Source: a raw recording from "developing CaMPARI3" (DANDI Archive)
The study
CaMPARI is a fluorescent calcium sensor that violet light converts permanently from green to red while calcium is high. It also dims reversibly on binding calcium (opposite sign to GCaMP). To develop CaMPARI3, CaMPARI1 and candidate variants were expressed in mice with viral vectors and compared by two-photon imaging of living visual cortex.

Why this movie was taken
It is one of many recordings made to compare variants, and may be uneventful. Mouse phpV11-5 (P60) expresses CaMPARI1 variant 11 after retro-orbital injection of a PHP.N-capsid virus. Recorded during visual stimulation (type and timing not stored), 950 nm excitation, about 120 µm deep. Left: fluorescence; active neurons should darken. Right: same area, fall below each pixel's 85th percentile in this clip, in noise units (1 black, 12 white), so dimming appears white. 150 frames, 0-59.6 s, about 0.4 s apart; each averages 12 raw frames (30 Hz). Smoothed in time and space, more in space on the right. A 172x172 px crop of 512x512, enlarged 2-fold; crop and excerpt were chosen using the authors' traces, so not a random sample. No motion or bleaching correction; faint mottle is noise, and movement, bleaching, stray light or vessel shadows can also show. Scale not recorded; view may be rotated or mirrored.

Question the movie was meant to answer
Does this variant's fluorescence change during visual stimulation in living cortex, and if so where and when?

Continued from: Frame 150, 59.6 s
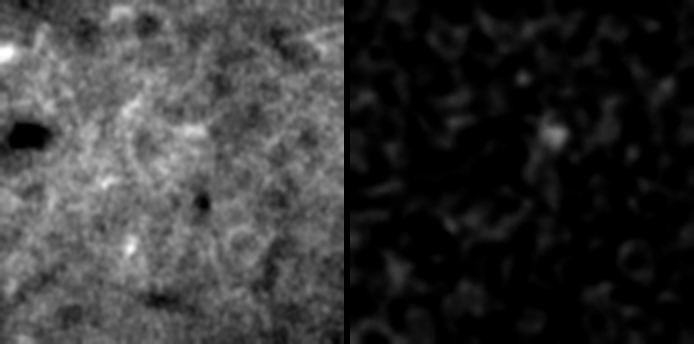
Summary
Spikes and synaptic input admit calcium into cortical neurons. Calcium binds CaMPARI1 variant 11 and dims it, and brightness returns as pumps, exchangers and stores clear the calcium. One neuron, a ring-like cell body beyond the small central gap that is visible throughout, responds four times: by about 5% at 2.0 s, 8% at 7.2 s, 18% at 14.8 s and 6% at 32.0 s. Each response starts within about a second and recovers fully, as bursts of spikes would produce. It is silent for the last 27 s.

The neuropil dims by 1-2% across the whole field several times, most at 14.8, 20.4 and 44.0 s. Tissue position and fine structure barely change at the latter two, so depth shifts are not needed. Shared synaptic calcium or small changes in light could cause this. At the bright central process, brightness steps down by about 6-7% around 25-26 s while tissue beside it brightens by about 4%. Local displacement explains that pair better than calcium; later variation there resembles that of other bright structures.

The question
Partly. The variant's fluorescence does change in living cortex, dimming reversibly at one cell body at 2.0, 7.2, 14.8 and 32.0 s. Measured against the tissue around it, each dip exceeds the fluctuations of similar-sized neuropil patches. The compact footprint and full recovery argue against bleaching or movement. A weak patch at 52.8 s might be a second cell, but was seen once.

Activity at the central process is unproven, and the origin of the neuropil dimming is unknown. Stimulus timing is missing, so no event can be called visually driven, and one neuron in a selected crop cannot rank this variant against others.

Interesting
1. The neuron recovers halfway in 0.5-1.6 s, taking longest after its largest response. Purified CaMPARI1 releases calcium with a half-time of about 2.4 s (0.29 per second) [PMC6202339], so this variant may unbind faster. Confidence is moderate, since rates in neurons can differ from those in solution and smoothing blurs the shortest event. Stopped-flow measurement of this variant and simultaneous patch recording would test it.

2. The neuropil dips coincide with the neuron at 14.8 s but not at 20.4 or 44.0 s. Neuropil in mouse visual cortex is known to share activity over at least 200 µm [PMC5519560], which fits, yet other recordings in this dataset show field-wide changes of 1-3% too, and those compared over the same time from recording start do not line up. I am sure of the dips, unsure of the cause. Logging laser power, stimuli, locomotion and pupil size, with a calcium-insensitive label, would separate calcium from light.

3. The paired change around 25 s mimics a lasting calcium rise, because the map compares each place with its own brightest period. I am fairly sure it is not a simple calcium signal. A second, calcium-insensitive label and a z-stack would show whether a process moved.

